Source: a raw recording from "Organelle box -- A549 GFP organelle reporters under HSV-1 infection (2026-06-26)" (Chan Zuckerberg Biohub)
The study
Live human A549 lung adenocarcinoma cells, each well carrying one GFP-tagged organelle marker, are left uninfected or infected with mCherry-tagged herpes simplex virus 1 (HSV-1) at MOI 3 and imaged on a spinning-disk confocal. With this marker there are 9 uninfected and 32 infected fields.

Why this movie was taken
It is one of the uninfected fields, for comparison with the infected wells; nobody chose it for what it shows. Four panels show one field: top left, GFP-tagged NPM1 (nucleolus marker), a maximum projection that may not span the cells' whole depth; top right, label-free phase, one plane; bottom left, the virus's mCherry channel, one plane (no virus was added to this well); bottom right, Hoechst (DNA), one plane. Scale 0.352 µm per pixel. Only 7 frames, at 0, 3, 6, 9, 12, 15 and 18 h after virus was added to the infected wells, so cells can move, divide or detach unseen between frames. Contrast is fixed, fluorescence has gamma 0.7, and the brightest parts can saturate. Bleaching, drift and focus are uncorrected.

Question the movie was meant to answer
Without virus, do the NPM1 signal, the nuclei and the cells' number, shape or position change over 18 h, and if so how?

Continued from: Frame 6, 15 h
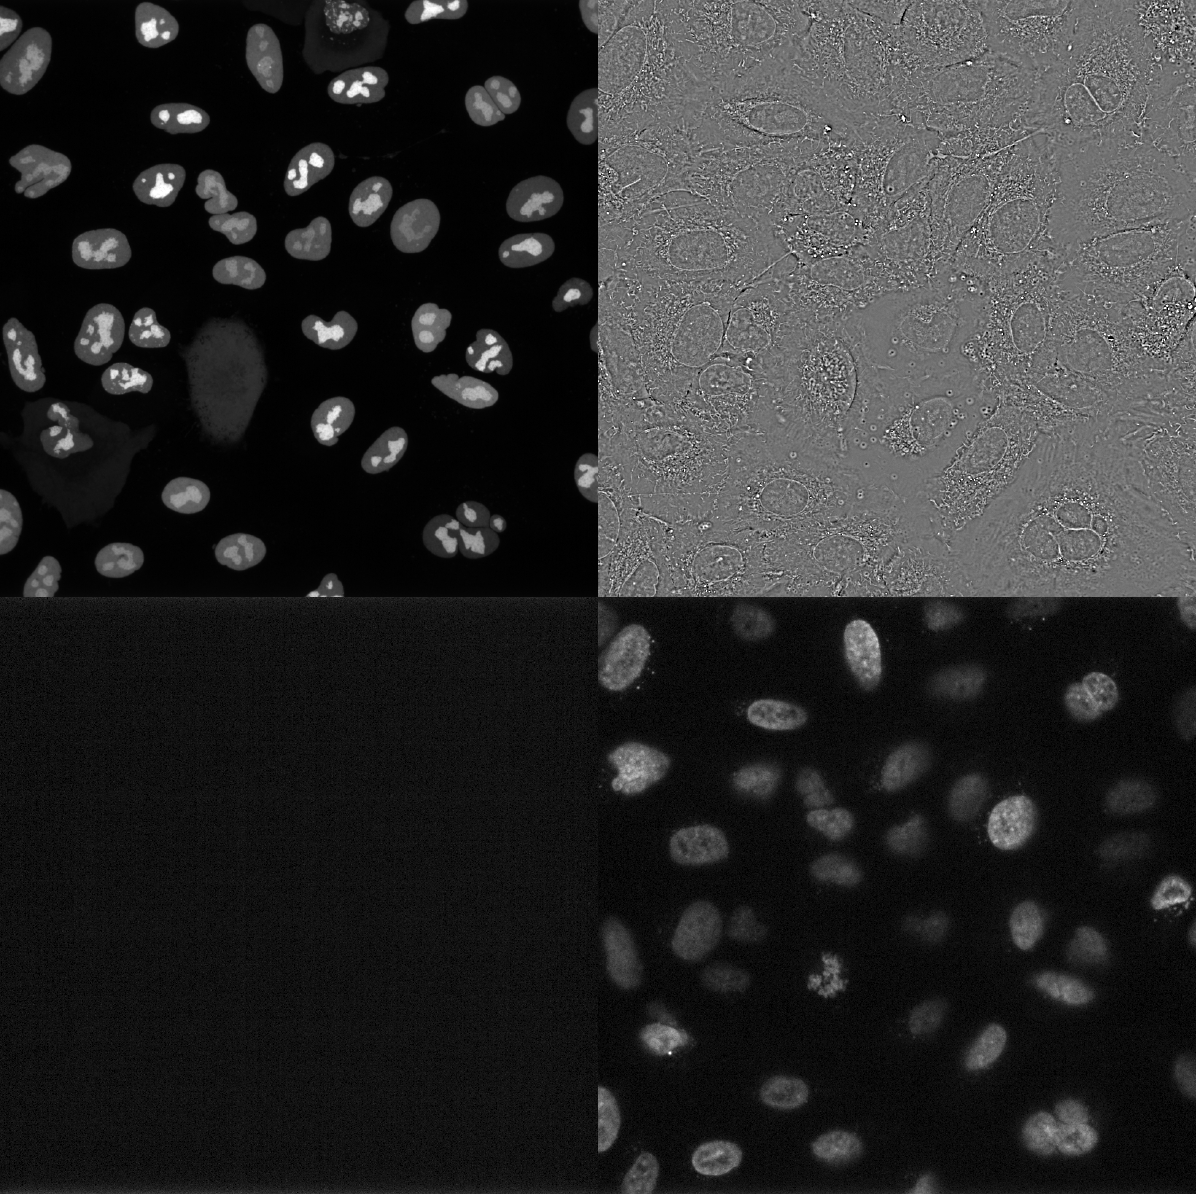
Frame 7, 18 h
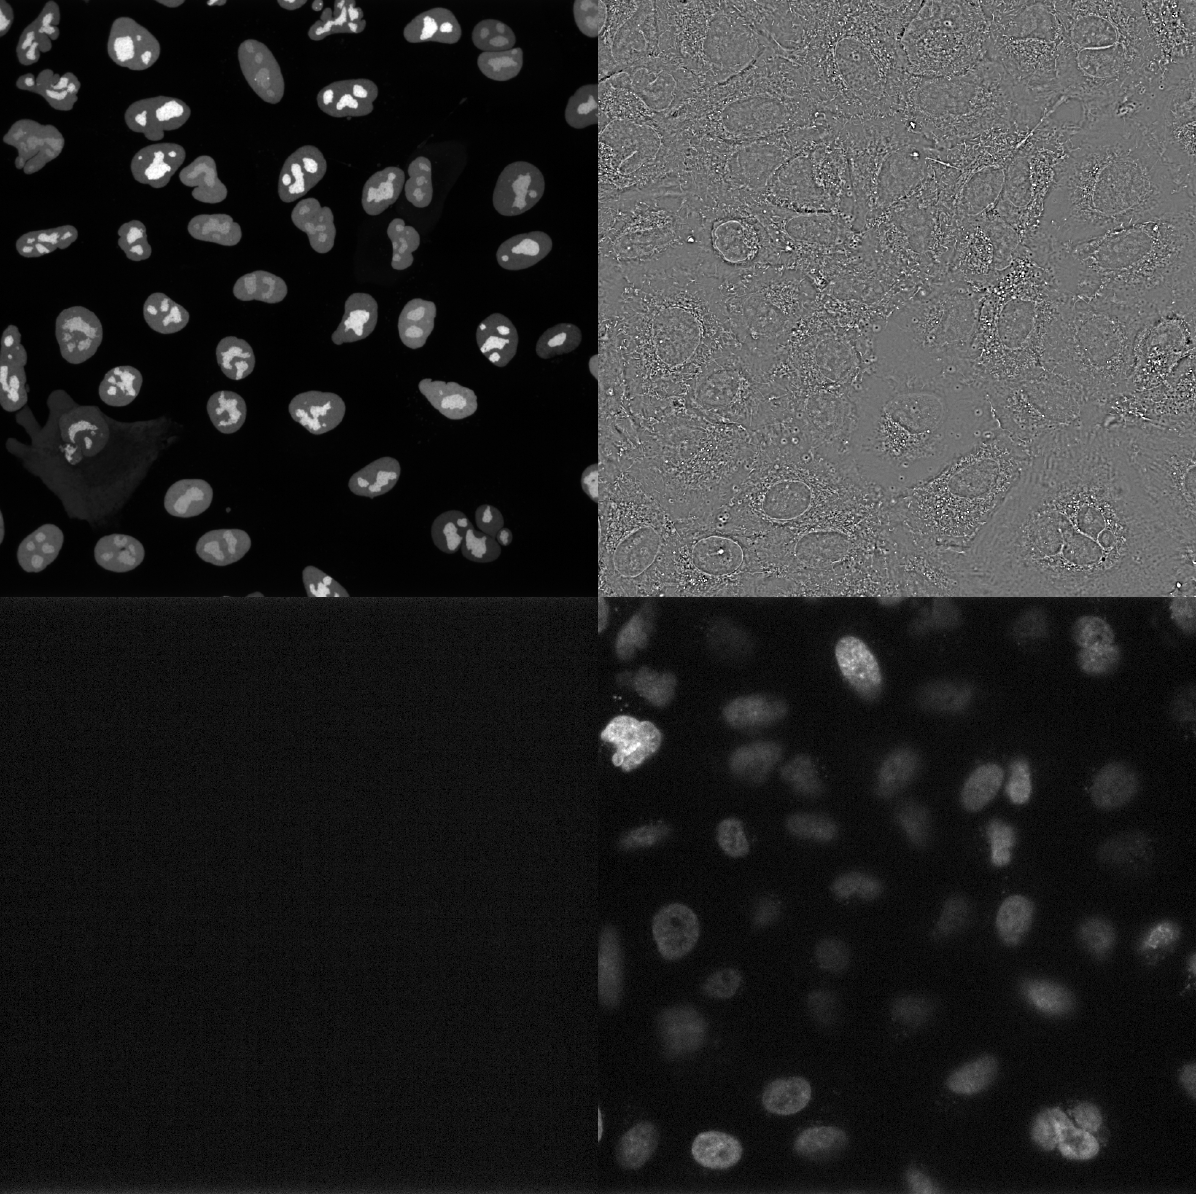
These cells are still cycling at 18 h, and each traceable division restores the nucleolus. The mid-sheet prometaphase cell has given two small nuclei with bright nucleoli and cleared cytoplasm, so mitosis, NPM1 re-import and nucleolar rebuilding can fit within 3 h. To its upper right, a large nucleus with bright, speckled Hoechst and weak nucleolar contrast, probably late G2 or prophase at 15 h, has become two lobed nuclei in a faintly NPM1-filled cytoplasm, as in early G1. Two other large nuclei toward the left have probably also divided.

The abutting pair near the top is still together, strengthening the case for failed cytokinesis. The lower-left cell keeps both nucleoli and cytoplasmic NPM1, the latter now about 1.5 times brighter, with a small nuclear fragment. Its probable envelope defect has therefore persisted or recurred, two cases that single snapshots 3 h apart cannot separate; in lamin-deficient fibroblasts, ruptures repeat and nuclear signal recovers with a halftime averaging about an hour (PMC4962089).

Without virus, nuclei in view rose to about 50, through division plus some immigration, as the sheet filled in. NPM1 showed no sheet-wide loss or dispersal.

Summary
These A549 cells moved, divided and rebuilt their nucleoli while filling open substrate. In other work, NPM1 concentrates in the granular component during ribosome assembly (PMC4786410), disperses at mitosis as Cdk1–cyclin B shuts down rRNA synthesis (PMC4449194), and is re-imported as envelopes reform.

At 0 h, the cells in view were in interphase with distinct nucleoli; two abnormal cells also had cytoplasmic NPM1, which cleared by 3 h. By then the gap within the sheet had closed, and a mitotic cell at 6 h held diffuse NPM1. At 9 h, one nucleus had condensing chromatin and evenly spread NPM1 still confined to it, while a probable daughter pair had bright nucleoli plus cytoplasmic NPM1. More small, paired nuclei followed at 12 h. The prometaphase cell at 15 h was replaced by two nuclei with nucleoli at 18 h, so dispersal and rebuilding can probably fit within 3 h. By then the sheet was nearly continuous. A few cells kept lobed, multiple or micronucleated nuclei.

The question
Partly answered. Nuclei in view rose from about 25–30 at 0 h to about 50 at 18 h, through probable divisions plus immigration. Cells spread and moved until open substrate fell from roughly a quarter of the field at 0 h to about 12–14% at 6 h, 5% at 9 h, 1% at 12 h and almost none from 15 h. NPM1 stayed nucleolar in most cells; dispersal or cytoplasmic spread was confined to mitotic, recently divided or abnormal cells (0 and 6–18 h), with no sheet-wide loss. Nuclei changed shape individually: some smoothed, and many probable daughters were small and lobed.

Three-hour gaps leave most lineages, division rate and cell loss uncertain; two lower-sheet nuclei that came apart by 6 h were probably overlapping before, not new. Saturation, focus and possible bleaching prevent reliable measurement of total NPM1 or Hoechst. Two other uninfected fields of this well gained nuclei similarly (about 1.6–1.7-fold by automated count, against 1.8-fold here), but fields of one well are not independent.

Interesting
1. The lower-left cell held cytoplasmic NPM1 alongside nucleoli at 15 and 18 h, after a clear cytoplasm at 12 h, while its probable sister did not leak. Traceable post-mitotic cells cleared theirs by the next frame. This could mean persistent or repeated envelope rupture or defective import; moderately likely. Test with an NLS reporter, lamin and BAF (a rupture-site marker), imaged every few minutes.

2. A probable telophase pair at 12 h, in place of a blebbed nucleus, abutted at 15 and 18 h. A bottom-right cell was already multinucleate at 0 h, with cytoplasmic NPM1 that cleared by 3 h, and kept several nuclei and a micronucleus through 18 h. Failed cytokinesis may generate multinucleated cells here; moderately sure for the pair, while the second cell's origin predates the movie. Its early haze fits a recent faulty mitosis or a repaired rupture. Test with a membrane marker and frequent imaging, including unlabelled parental A549 to check whether the tag or Hoechst illumination contributes.

3. The upper-left lobed nucleus stayed misshapen, and its Hoechst was much brighter at 18 h. This could be chromatin condensation, extra DNA or simply focus; low confidence. Test with Hoechst z-stacks, phospho-histone H3 and lamin staining.

